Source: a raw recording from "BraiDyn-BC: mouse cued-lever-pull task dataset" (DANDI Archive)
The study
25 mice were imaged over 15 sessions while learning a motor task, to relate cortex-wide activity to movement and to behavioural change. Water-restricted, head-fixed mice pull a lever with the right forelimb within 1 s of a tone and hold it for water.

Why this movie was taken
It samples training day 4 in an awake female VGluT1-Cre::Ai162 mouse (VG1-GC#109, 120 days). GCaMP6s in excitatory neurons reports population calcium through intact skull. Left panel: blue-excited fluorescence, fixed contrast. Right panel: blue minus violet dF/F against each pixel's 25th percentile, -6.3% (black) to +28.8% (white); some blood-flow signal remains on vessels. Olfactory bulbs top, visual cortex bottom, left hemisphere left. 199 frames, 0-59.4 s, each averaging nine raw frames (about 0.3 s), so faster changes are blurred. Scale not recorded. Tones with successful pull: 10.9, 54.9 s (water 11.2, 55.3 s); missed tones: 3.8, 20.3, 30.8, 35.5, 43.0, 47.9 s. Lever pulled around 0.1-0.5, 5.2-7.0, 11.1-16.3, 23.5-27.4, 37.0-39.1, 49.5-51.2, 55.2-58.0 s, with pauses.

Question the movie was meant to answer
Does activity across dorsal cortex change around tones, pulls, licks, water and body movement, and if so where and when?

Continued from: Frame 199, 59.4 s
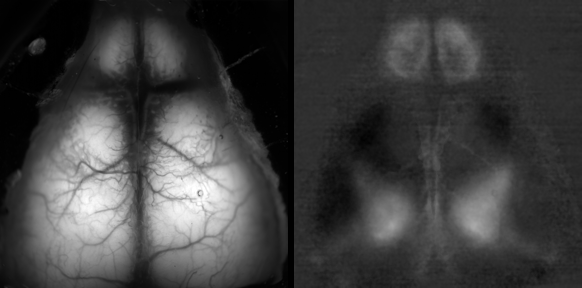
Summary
Excitatory neurons across the dorsal cortex fire in linked bilateral groups, and GCaMP6s reports their pooled, slowly decaying calcium. This cortex moved mainly between two states. In the frontal-whisker state, motor and barrel cortex were active, often down the lateral strip (3.6, 9.6-10.5, 18.6, 32.7-33.3, 53.7 s), while the body was nearly still (load sensor about 0.2 of average). In the limb-trunk state, paired parietal cores were active, medial frontal and usually barrel cortex were low, and the olfactory bulbs were often on (11.4-16, 24.6-27, 36.6-39, 48.6-51.6, 55.8-58 s), with load about 1.6. Over 2 s bins the cores and bulbs track body movement closely (r about 0.88 and 0.82); frontal cortex does not. Near-global troughs separated many bouts (2.1, 21.6, 31.8, 47.1 s), probably deepened by delayed blood absorption. Posterior visual cortex activated strongly at 16.8, 28.2 and 45.0 s. Whisking, sniffing and arousal were not recorded. The states recurred with and without reward, so they follow behaviour more than outcome.

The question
Yes, for tones, licking and body movement. After all eight tones, answered or missed, retrosplenial cortex rises within about 0.6 s (mean 6%), usually with posterolateral and limb-trunk cortex (20.4, 30.9, 43.2, 48.0 s); similar spontaneous rises occur, but time-shifted tone sets never matched this mean. Without licks the response then faded (20.3, 30.8 s) or narrowed (43.0 s). After the missed 3.8, 35.5 and 47.9 s tones the mouse licked 0.3 s later, limb-trunk cortex switched on, and a pull came at 1.4-1.6 s, so these were probably late responses. Limb-trunk cortex rises within about 0.3 s of all six lick-bout onsets, but up to 1.2 s before pull onset, so lever movement does not start it. It stays active through every longer pull while medial frontal cortex is quiet (50.7 s). Frontolateral activation preceded the first successful tone (10.5 s), began with the second (54.9 s) and occurred without either (32.7 s). Unrewarded pulls gave a similar sequence, so no distinct water response is separable. Two successes are too few.

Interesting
1. The retrosplenial-posterolateral tone response appears even when the mouse does nothing. It recurs after every tone in two other sessions of this mouse (days 2 and 5). In other mice, a sound can excite visual cortex through small evoked body movements (PMC9905016), so hearing and twitching are not separable here. The timing is fairly clear, the cause uncertain. Film face and body, and play tones outside the task.

2. Forelimb cortex changes sides during several pulls: the right spot, on the pulling limb's own side, leads early (11.4, 24.3, 48.6, 55.8 s), and the left patch is slightly ahead later in three of them (12.3, 25.2, 50.7 s). The left forelimb may brace first while the right holds. The differences are small and the area's identity is a guess. Map forelimb cortex by touching each paw, and track both paws.

3. Posterior visual cortex, often stronger on the left, activates around release of two long pulls (16.8, 28.2 s) but also at 45.0 s without a pull, licks or much body movement, and falls at 58.5 s; the right side lit up alone at 24.6 s. Eye movement, arousal or changed visual input could drive it; confidence is low. Track the pupil and eyes, and repeat in darkness.

